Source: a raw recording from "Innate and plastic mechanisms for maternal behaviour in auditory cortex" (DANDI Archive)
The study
Virgin female mice can learn to retrieve isolated, calling pups while co-housed with a mother and litter. The authors imaged calcium in excitatory or inhibitory auditory cortex neurons of female mice during pure tones, pup calls and tempo-morphed calls, to ask how much call sensitivity is innate and how experience and oxytocin shape it.

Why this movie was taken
It is one of many recordings, from a control for hearing calls under the microscope on three consecutive days without co-housing. This pup-naive C57BL/6 virgin female is on day 3. Calls with changed intervals between syllables were played; the session label includes 61f, listed as a prototypical call, and numbers whose meaning is not explained. Sound times are not stored. One grey panel shows in vivo two-photon imaging of a calcium indicator (type not recorded) in excitatory neurons; a cell brightens as calcium rises with firing. The clip covers 59.14 s, 232 frames about 0.26 s apart, from raw frames 473-706 of 2020. Each frame is a running mean of 3 frames (0.8 s), lightly smoothed, with fixed contrast, so brief events are blurred in time. Motion and bleaching are uncorrected; scale is not recorded, and orientation may be rotated or mirrored.

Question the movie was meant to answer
Which excitatory neurons, if any, change in brightness while morphed pup calls are played to a pup-naive female, and when?

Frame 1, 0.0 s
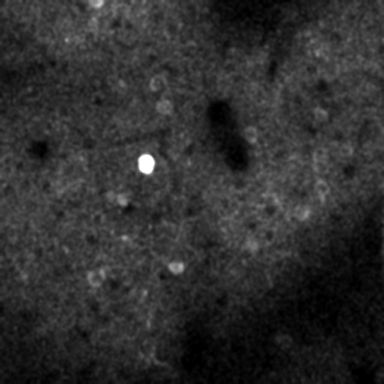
This is the auditory cortex of a living, pup-naive female, where excitatory neurons receive sound-driven input from the thalamus and from one another while local inhibitory cells restrain them. When such a neuron fires, calcium enters through voltage-gated channels and binds the indicator; the signal then fades as calcium is pumped out, so brightening is a delayed report of spiking. Morphed calls test whether these cells care about syllable timing before any experience with pups. In other work, excitatory responses to sound are sparse, and maternal experience with oxytocin broadens tuning to call tempo.

At this moment most cell bodies look quiet: several are faint rings, as expected when indicator fills the cytoplasm but is kept out of the nucleus. The grainy glow between them is neuropil, the mesh of labelled dendrites and axons. The elongated dark gap is probably a blood vessel, and the broad dark area on one flank may lie in a vessel's shadow or express little indicator. One soma is saturated and filled, with no visible nucleus; it could be firing strongly, or be overloaded with indicator or unhealthy. A smaller soma is moderately bright. A single frame cannot separate activity from expression, so these are baselines for comparison.

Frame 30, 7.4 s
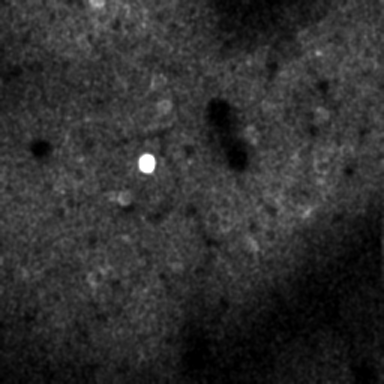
The brightest neuron is firing in separate bouts. Its calcium signal fell out of saturation by about 2.3 s and kept sinking until, at 4.9 s, the soma was a dim disc with a slightly darker centre. It then jumped back within about half a second, saturated by 5.6 s, and is still there. A steep rise and slower fall fit a spike burst that lets calcium in faster than pumps and buffers clear it. From 5.6 to 6.1 s several thin processes lit briefly, one leaving the soma and others running some distance from it, including one alongside the large vessel. They are probably its dendrites loading with calcium from back-propagating spikes, though the farther ones cannot be traced to this soma. This recovery answers the earlier worry: the cell is active, not permanently overfilled or dying.

The smaller bright soma, near the dark flank, fired a short burst of its own: it rose to saturation by 0.5 s with a thin process beside it, then was dim by 2.6 s. It stayed dim when its neighbour fired again, so the two do not simply share one drive. The adjacent soma pair barely changed, which argues against focus drift as the cause. Sparse firing like this could be call-evoked or spontaneous; without sound times, neither can be assigned.

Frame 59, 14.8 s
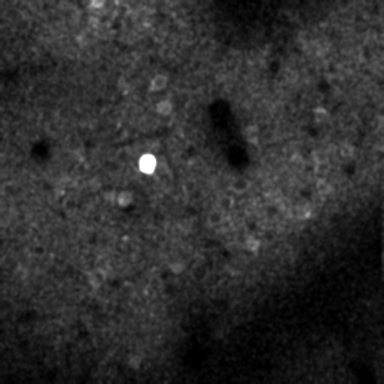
The brightest neuron has completed another calcium cycle and fired again. Its soma held at or near saturation from 5.6 to 10.0 s, long enough to suggest continued spiking, and then sank to a faint disc by 13.6 s as pumps and buffers cleared the calcium. By 14.1 s it was saturated again, a rise within about half a second against a fall lasting more than three seconds. Clipping hides the true peak, so burst sizes cannot be compared. The two visible onsets lie roughly 8.5 s apart; that spacing could reflect repeated sounds or intrinsic bursting, and two events cannot separate them.

A faint process beside this soma appears again with the new burst, which strengthens the dendrite reading. Small puncta elsewhere brightened at 10.0 s and, near the soma pair, at 12.3 s, while this cell's calcium was falling. They are probably dendritic or axonal segments of other neurons, active independently. Neighbouring somata show no comparable transient, so strong firing remains sparse.

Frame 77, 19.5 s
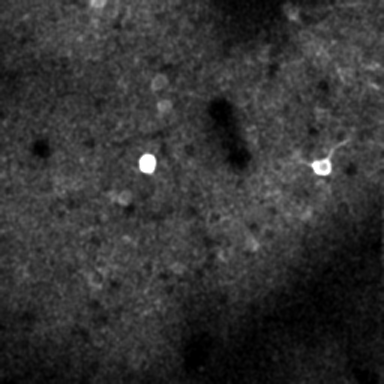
A second excitatory neuron has now fired strongly. Its soma, near the dark flank, was a faint ring through 18.7 s, slightly brighter at 15.6 s, and by 19.5 s its cytoplasm was saturated around a darker nucleus. That nuclear exclusion suggests a healthy cell. Two processes lit with it, probably dendrites loaded with calcium by back-propagating spikes. Thin streaks farther out and a small body beyond them also brightened; they could be its more distant branches or other neurons recruited with it.

The first neuron cleared its calcium to a dim disc by 17.9 s and was saturated again by 18.4 s, before the new cell lit. Shared input is possible, but the first cell's earlier bursts passed without this partner. Its newest onset came only about 4 s after the last, which weakens the idea of a fixed rhythm of 8 to 9 s. Most other somata stayed quiet, so the activity remains sparse and cannot be assigned to calls.

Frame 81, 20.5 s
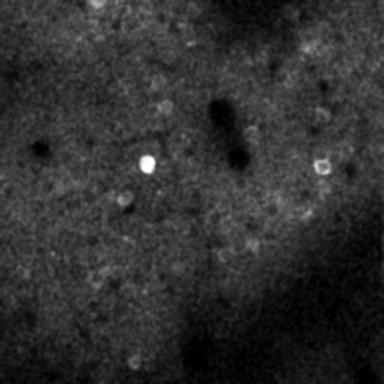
The second neuron is clearing its calcium, dendrites first. Its two processes fade within about half a second and are almost lost by 20.2 s, while the soma dims more slowly to a clear cytoplasmic ring around its nucleus by 20.5 s. Thin dendrites have more membrane per volume, so pumps probably empty them sooner; in mouse visual cortex, indicator signals also decay more slowly in somata than in dendrites [PMC6974354]. The quick fall suggests a short burst, whereas the first neuron stays near saturation and only begins to soften at its edge, as if it had fired longer or holds more indicator.

The distant streaks and small body also fade, which still does not show whose they were. Other somata brighten modestly: one beside the dark flank peaks at 19.7–20.0 s and has lost about half of that gain by 20.5 s, and a remote one appears by 20.0 s and persists. Staggered, weak spiking could explain this. However, another remote soma also appears and fades with the flank cell, other faint rings sharpen and one of the soma pair fades, so slight focus movement may contribute.

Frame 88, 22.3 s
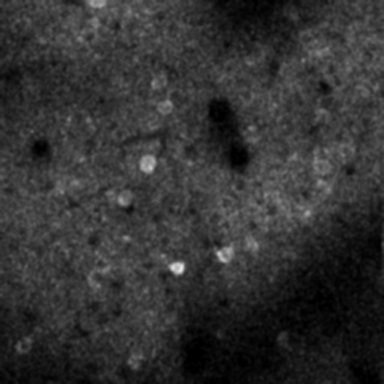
Two excitatory neurons near the dark flank have begun brightening almost together, and neither is new. The stronger is the smaller bright soma that burst in the first second; the other is the flank soma that brightened at 19.7 s. Both were faint again by 21.2 s, start to rise by 21.8 s and are still rising at 22.3 s. A shared thalamic or local cortical input could recruit the two together, but the 0.8 s averaging blurs their true order, and one pairing could be chance. Their neighbour holds nearly steady as the stronger cell climbs, so focus drift alone cannot explain that large rise.

The partner needs more caution. It was not visible as a cell body before 19 s, and it emerges together with faint somata inside the dark flank and at a distant edge, so a depth shift may be carrying it into the plane as well as, or instead of, spiking.

The first neuron has stopped firing hard enough to hold its calcium up: it leaves saturation and sinks smoothly to a textured disc. The second is back to a faint ring, which supports a short burst. Strong activity has thus passed to a different cell rather than spreading across the population.

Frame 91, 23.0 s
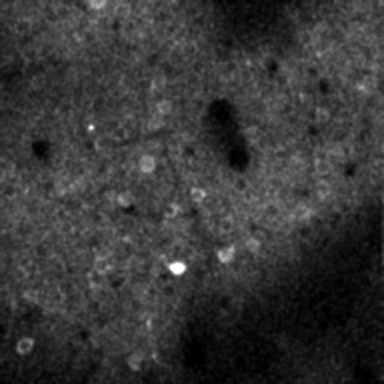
The two neurons that began firing almost together have parted. The stronger one goes from a bright soma to full saturation by 22.8 s and stays there, so calcium entry probably still outpaces clearance. Its partner stops rising and is slightly dimmer by 23.0 s, as expected after a shorter burst. If they share an input, they do not respond to it equally. A small process beside the stronger cell peaks at 22.8 s, then fades while the soma stays full, consistent with faster clearance in a thin dendrite.

Two more somata emerge between this pair and the first neuron, faintly at 22.8 s and as cytoplasmic rings by 23.0 s; they may be starting to spike. A distant punctum also flares, probably a dendritic or axonal segment. However, faint somata elsewhere fade and small dark vessel-like profiles change, so slight focus movement could contribute to the new rings. The first neuron keeps clearing its calcium.

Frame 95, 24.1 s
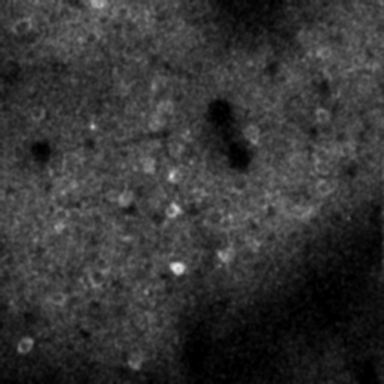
The stronger of the paired neurons has passed its peak: its soma stays saturated through 23.3 s, softens from 23.6 s, and by 24.1 s shows a slightly darker centre, as expected when firing slackens and clearance overtakes calcium entry. Its partner also dims, and the first neuron sinks to a faint, patchy disc.

The two somata that emerged between them now diverge. The one nearer the stronger cell brightens into a clear cytoplasmic ring and holds, which favours real spiking, while the other peaks by 23.3 s and has lost about half of its gain by 24.1 s. Beside them a further soma emerges from 23.3 s and is brightest at 24.1 s. These staggered rises and falls could reflect small local bursts, since one change of focus would not peak at three different times in neighbouring cells.

However, faint rings also emerge at distant sites, including beside the large vessel, as some small vessel-like profiles lose contrast. A slight depth shift therefore probably explains many of those weak rings and may exaggerate the fade of the partner and of the other soma.

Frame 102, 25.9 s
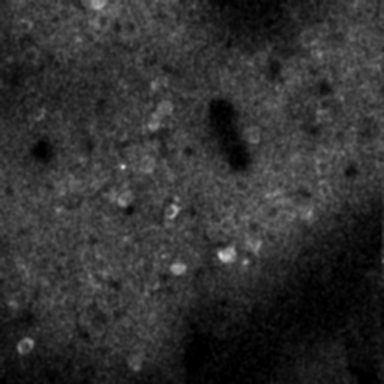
The stronger of the paired neurons is now clearing its calcium, sinking to an even, moderate disc by 25.9 s, while its partner along the dark flank recovers. The partner brightens again from 24.1 to 24.8 s and then holds a bright plateau. A second burst of its own is possible, which would weaken the case for one shared drive, but the focal plane drifts in the same seconds and could lift it too. A small body beside it lights by 25.1 s and persists, perhaps its loaded dendrite.

The soma with the clear ring stays bright to 25.3 s, then dims. The further soma loses about half of its gain by 25.1 s and is nearly gone by 26.1 s, a fall over about two seconds that fits calcium clearance. A punctum near the stronger cell flares at 25.1–25.3 s while that soma is falling. It is the same spot that lit with the soma at 22.8 s, so either a dendritic segment of that cell is now active without a somatic burst, or the spot belongs to another neuron and the first coincidence was chance.

A more distant punctum appears then and holds. Faint rings also vanish as the vessel's outline changes, so a depth shift probably accounts for many of the weakest changes.

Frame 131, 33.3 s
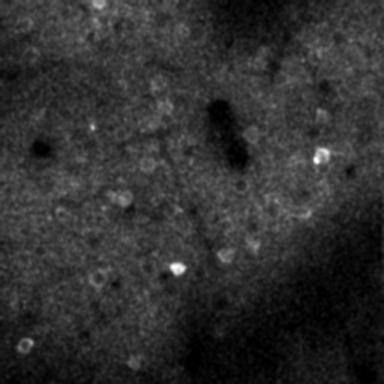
The stronger of the paired neurons fires a run of separate bursts, and two other excitatory neurons join in one after the other. The stronger cell dims until 27.4 s, then peaks at 28.7 s and again at 31.2 s, falls back each time to a moderate disc, and is climbing once more at 33.3 s. The two peaks lie about 2.5 s apart, with calcium only partly cleared between them. Such spacing could follow repeated sounds or intrinsic bursting, and without sound times neither can be assigned.

A neuron beside the large vessel is a faint ring at 28.4 s. By 29.7 s its cytoplasm is bright around a darker nucleus and a thin process trails from it, probably a dendrite loaded by back-propagating spikes. It is mostly cleared by 30.7 s, which suggests a short burst. A neuron farther from the vessel, touching the cell that fired at 19.5 s, is barely visible at 32.0 s and near saturation at 33.0–33.3 s, while that neighbour stays close to baseline. Adjacent cells therefore need not fire together. Most somata do not rise with these events, so slight depth shifts cannot explain them.

The stronger cell's partner instead fades slowly to a dim disc without following the bursts, further weakening the shared-drive idea. The clear-ring soma also fades by 29.7 s.

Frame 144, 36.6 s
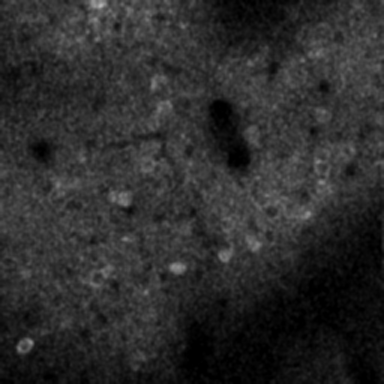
The two most active neurons now clear their calcium. The neuron that joined last, farther from the vessel, drops from near saturation to a faint ring by 34.3 s and almost merges with the neuropil by 34.8 s, which fits a brief burst like that of the vessel-side cell. The stronger of the paired neurons completes a third burst in full saturation at 33.8 s, again about 2.5 s after the last. It loses half of its signal within about 0.8 s, then lingers as a moderate disc to 36.6 s. Its repeated bursts probably left more calcium to extrude, though a few late spikes could also prolong the fade.

Its partner along the dark flank nearly disappears by 35.1 s and is bright again at 36.1 s. The stronger cell's fall also pauses around 36 s, and the remote ring-shaped soma at the far edge dips and recovers at almost the same time. Cells this far apart changing together, while small vessel profiles shift, point to a depth shift for much of the dip and return, so a new burst in the partner is not established. No strong burst appears and other somata stay near baseline, so firing is now at a lull.

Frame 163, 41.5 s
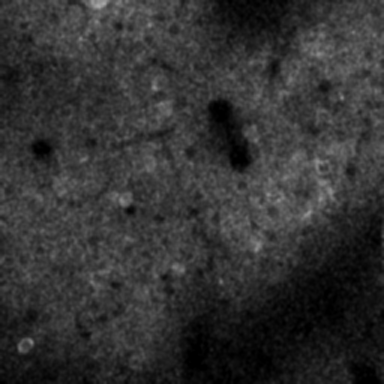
The lull continues: no excitatory neuron reaches saturation, and the last active cells clear their calcium. The stronger of the paired neurons sinks from a moderate disc to a faint one by 38.9 s, while its neighbour along the dark flank is lost into the neuropil by 37.4 s and does not return. That fits a small burst ending, though so fast a loss probably includes some focus movement.

The stronger cell brightens again at 40.7 s and is dim by 41.5 s. A distant punctum seen at 36.6 s returns and fades with it, so a depth shift competes with a brief burst. The remote ring-shaped soma fades out by 39.9 s and reappears at 41.5 s around a dark nucleus; it may have spiked, or come back into the plane.

Neuropil near the dark flank is slightly brighter at 41.5 s, possibly from synaptic input or scattered dendritic activity. However, vessel profiles change too, so no population response can be claimed.

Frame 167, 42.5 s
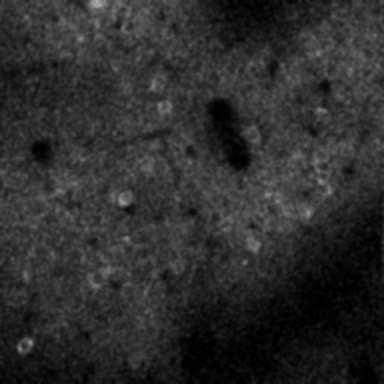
The lull in firing holds: no excitatory neuron approaches saturation. The diffuse neuropil glow between the large vessel and the dark flank weakens through 42.2-42.5 s. If that glow was calcium in many fine dendrites and axons, it was brief and recruited no strong somatic burst, as might happen when inhibition or weak input keeps most cells below spike threshold.

Several somata meanwhile become clearer rings by 42.2 s, including the cell beside the large vessel and others on both sides of it. Cytoplasm outlined around dark nuclei at scattered sites, with little gain in brightness and slight changes in the vessel's outline, points to a small depth shift more than shared spiking. The same shift could explain part of the neuropil loss. The remote ring-shaped soma stays bright, so its return has lasted at least a second without settling whether it spiked.

A punctum beyond the vessel peaks at 41.7 s and is lost by 42.5 s, perhaps a dendritic or axonal segment briefly active or crossing the plane.

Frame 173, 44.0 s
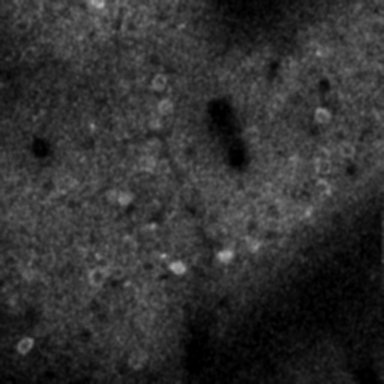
The lull ends as two excitatory neurons near the dark flank load with calcium almost together. One soma begins to emerge by 43.3 s and the other by 43.5 s, and both are still rising at 44.0 s, now the brightest of the local cells. They are probably the earlier flank pair, re-engaged by shared input or by coincidence. A small body beside the first lights by 43.5 s and stays lit, perhaps its dendrite.

A depth shift accompanies this: the cell beside the large vessel fades, the thin vessel-like line breaks up, and several faint rings appear beyond the vessel. The two somata brighten far more than those rings, which favours spiking, but already active cells sliding into the plane could look similar. The earlier lull may therefore have been partly lost focus. Beyond the vessel, another soma fills out from 43.8 s, too modestly to separate firing from focus. No call can be assigned.

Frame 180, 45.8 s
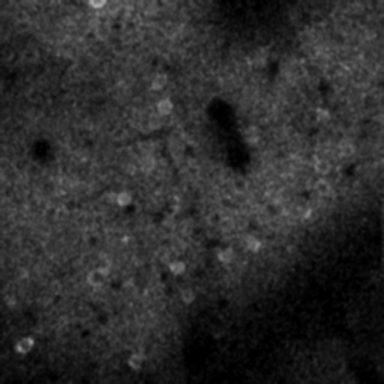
The two excitatory neurons near the dark flank have ended a modest burst without reaching saturation, and clearance now outpaces calcium entry. The first softens by 44.5 s and the second mostly after it; by 45.8 s the second is a faint, uneven soma while the first remains slightly brighter. The small body beside the first is lost by about 44.5-45.1 s, ahead of its soma. That fits a thin dendrite but does not prove the connection, since this spot also flared at 25.1 s while the soma was falling and stayed dark through the soma's strong bursts from 28.7 to 33.8 s. Their neighbour farther along the flank brightens slightly at 44.5 s and holds.

A tapered soma with a short process, perhaps a pyramidal cell, appears near the first of the pair from 44.5 s, is brightest at 45.1 s and has lost about half of its gain by 45.8 s. A curved process farther away follows a similar course. Both could be brief calcium signals, but the thin vessel-like line re-forms and a soma beyond the large vessel fades, so a depth shift could explain them and hasten the pair's decline. Neuropil near the flank also dims, so nothing here amounts to population recruitment.

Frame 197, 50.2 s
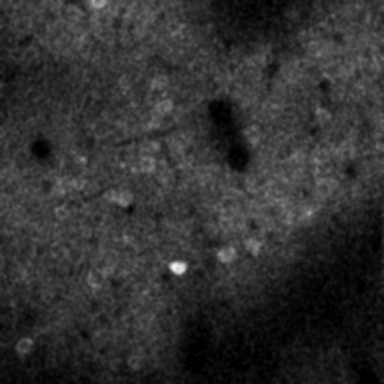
One excitatory neuron beside the dark flank, the stronger of the recent pair, has started a new burst that builds in steps. A small rise peaks at 47.1 s and is nearly gone by 47.6 s; the soma then brightens by 48.4 s, holds unevenly to 49.9 s, and climbs to near saturation by 50.2 s. This stepped build-up over about 3 s, unlike the abrupt onsets seen earlier, suggests repeated spiking that adds calcium faster than pumps remove it. Neighbours do not rise in parallel, so a depth shift alone cannot explain it.

Its partner disappears into the neuropil by 46.6 s, stays lost while the stronger cell loads, and returns from 49.9 s as a moderate soma at 50.2 s. The remote ring-shaped soma, far from the pair, dims by 48.1 s, is almost lost by 49.4 s and returns in the same fraction of a second as the partner, while small vessel profiles and the soma pair change. That coincidence points mainly to refocusing, though a small burst in the partner cannot be excluded. The same doubt applies to the slightly brighter neuropil near the flank. Clear strong firing is again confined to one cell.

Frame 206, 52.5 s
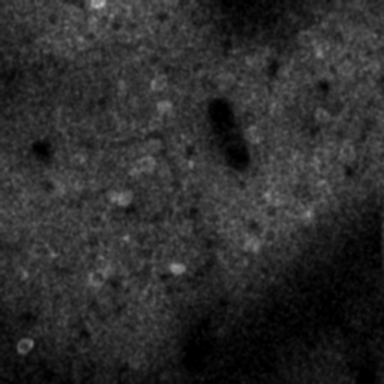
The neuron beside the dark flank has ended its strong burst. Its soma reaches saturation at 50.4–50.7 s, softens from 50.9 s and falls steadily to a moderate, even disc by 52.5 s. After the stepped climb of the previous seconds, this fits repeated firing that stopped, letting pumps and buffers overtake calcium entry.

Its partner is brightest at 50.4 s, dims gradually from then on and is almost lost in the neuropil by 52.5 s, while the next soma along the flank stays visible. The remote soma keeps its sharp ring until about 52.2 s, so calcium clearance after a small burst could explain part of the partner's fall. However, the thin vessel-like line bends and breaks up and the soma pair separates into two clearer lobes, so a depth shift probably hastened the loss. A punctum near the partner peaks at 51.7 s and fades, perhaps a dendritic segment briefly active or crossing the plane. No new strong burst replaces the one that ended.

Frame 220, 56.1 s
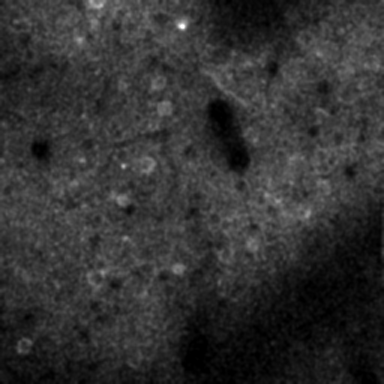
The neuron beside the dark flank finishes clearing its calcium: after a small rise at 53.5 s its soma sinks to a faint disc by 54.8 s and is little changed at 56.1 s, so it has not renewed its strong burst.

At 56.1 s a new signal appears in processes rather than cell bodies. A thin, fairly straight neurite lights beside one end of the large vessel, together with a strong, compact punctum farther out and a weaker one beside the first neuron. None was evident at 55.6 s. They are probably dendrites, perhaps carrying back-propagating spikes from a soma outside the plane, with the puncta as cross-sections; whether they belong to one neuron is unknown. The first neuron, silent since its last burst, is now a clear cytoplasmic ring around its nucleus and slightly brighter than before, far short of its earlier saturation.

The remote soma is lost by 54.3 s and returns with these processes. A depth shift is therefore likely and may contribute to the neurite and to the first neuron's clearer ring, but most nearby somata barely change as the neurite lights, which favours some real calcium entry.

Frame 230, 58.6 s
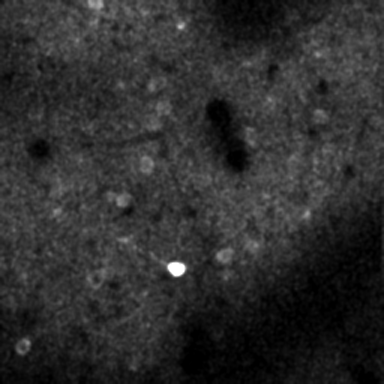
The stronger of the flank pair, the cell that last burst at 50.7 s, fires again and more strongly than before. Its soma is only modestly bright through 56.8 s, shows bright cytoplasm around a darker nucleus at 57.3 s, and is saturated by 57.9 s over a larger part of the cell than in its earlier bursts. A thin process then emerges from it toward a short bright segment, probably a dendrite loaded by back-propagating spikes. A similar process and the same segment lit with this soma in the first half second, which supports their belonging to it. Thin streaks farther out light from 57.9 s and could be more of its branches. By 58.6 s streaks and process are fading while the soma remains full, as in the dendrites of the neuron that fired at 19.5 s. That second neuron itself stays quiet.

The partner along the flank brightens by 57.9 s, peaks near 58.1 s and then eases. Shared input is possible, but the responses are unequal and the partner's visibility has repeatedly changed with focus.

The vessel-side neurite was gone by 57.3 s and the small punctum beside the first neuron nearly so, before this burst peaked, as expected of a separate brief signal. The outer punctum fades more slowly. The first neuron's ring fades and returns, so slight depth shifts continue, but they cannot explain this soma's large rise. No call can be assigned.

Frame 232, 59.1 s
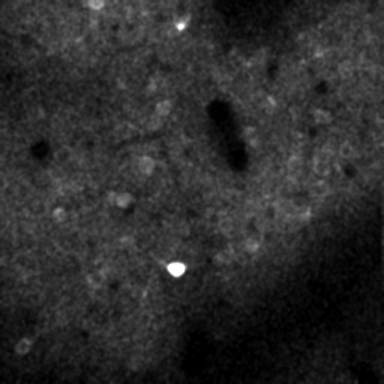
The neuron near the dark flank still holds a full calcium load while its dendrite empties. Its soma stays saturated through 59.1 s, whereas the distant streaks fade and the process shrinks to a short stub at the cell body. Faster extrusion in thin branches fits, with the thicker base clearing last, but clipping hides whether the soma has begun to decline.

The neighbour along the flank drops from a clear ring at 58.6 s to a faint trace. Its small burst may have ended, but the large vessel's outline changes and several rings blur, so a depth shift probably hastens this loss and perhaps the dendrite's. The outer punctum instead brightens and gains a short process, reversing its earlier fade; it may be a dendrite reloading with calcium or coming into the plane.

The clip thus ends with strong firing in one cell. Across it, bursts were sparse, mostly unsynchronised and repeated in a few neurons, and without sound times none can be called a response to morphed calls.

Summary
Excitatory auditory cortex neurons sum thalamic and local input under inhibition. When they spike, calcium enters quickly and is cleared over seconds, so the indicator reports bursts late. Here, strong bursts were sparse and two cells produced most of them. The first neuron began saturated, reloaded at 5.4, 13.8 and 18.2 s, then cleared and showed no later strong burst. One neuron near the dark flank burst at 0.5 s, fell silent, then peaked at about 23.0, 28.7, 31.2, 33.8 and 50.5 s and was saturated again from 57.6 s to the end, with a modest rise at 44.0 s. Others fired once: a second neuron at 19.5 s, three small somata at 23.3–25.3 s, a vessel-side cell at 29.7 s, and at 33.0 s a cell touching the second neuron. A lull lasted from about 37 to 43 s. A partner beside the flank cell brightened several times, from 19.7 s onward, but much of that followed changes in focal depth. Sparse firing agrees with awake rat auditory cortex, where sounds drive high rates in fewer than 5% of neurons at any instant [PMC2214813].

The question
The movie answers this partly. It shows which excitatory neurons changed and when: the first neuron (0.0–20.5 s), the flank neuron (0.5, 22.3–33.8, 44.0, 47.1–50.7 and 57.3–59.1 s), the second neuron (19.5 s), the vessel-side cell (29.7 s) and the second neuron's neighbour (33.0 s). Their large rises while neighbours stayed steady favour firing. The flank partner and the remote ring-shaped soma are ambiguous: after 36 s both rise and fall with dark landmarks that report focus, and axial shifts are known to cause intensity changes in such recordings [PMC7318612]. The movie does not show whether any burst followed a call, or which syllable interval mattered, because sound times are missing. Averaging and clipping also blur onset order and hide burst size.

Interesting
1. The first neuron burst repeatedly, then stayed dim for the last 35 s while the flank neuron became active. In two other recordings of this field both cells also burst, and the first cell resumed after a pause of about 14 s, so pauses seem part of its behaviour. Adaptation, a changed stimulus or drifting brain state could cause this one. The decline is fairly certain; its cause is unknown. Aligned sound times, repeated trials and silent controls, with pupil or movement tracking, would separate these.

2. The flank neuron's peaks at 28.7, 31.2 and 33.8 s were about 2.5 s apart. This could follow repeated sounds or intrinsic bursting. The timing is clear, its meaning is not; three peaks are few, and sound times would decide.

3. Processes lost signal before their soma after the 19.5 and 57.9 s bursts, suggesting faster calcium clearance in thin dendrites, as in visual cortex, where somatic signals decay more slowly [PMC6974354]. Confidence is moderate, since lower indicator content, clipping and depth shifts could mimic it. Faster, unclipped imaging with a calcium-insensitive structural marker would test it.

4. A neurite and puncta lit at 56.1 s without a bright soma, and the outer punctum was bright again with a short process at 59.1 s. These could be dendrites of out-of-plane cells or local dendritic events. Confidence is low to moderate. Fast volumetric imaging of sparsely labelled cells would trace each process to its soma and show whether that soma spiked.

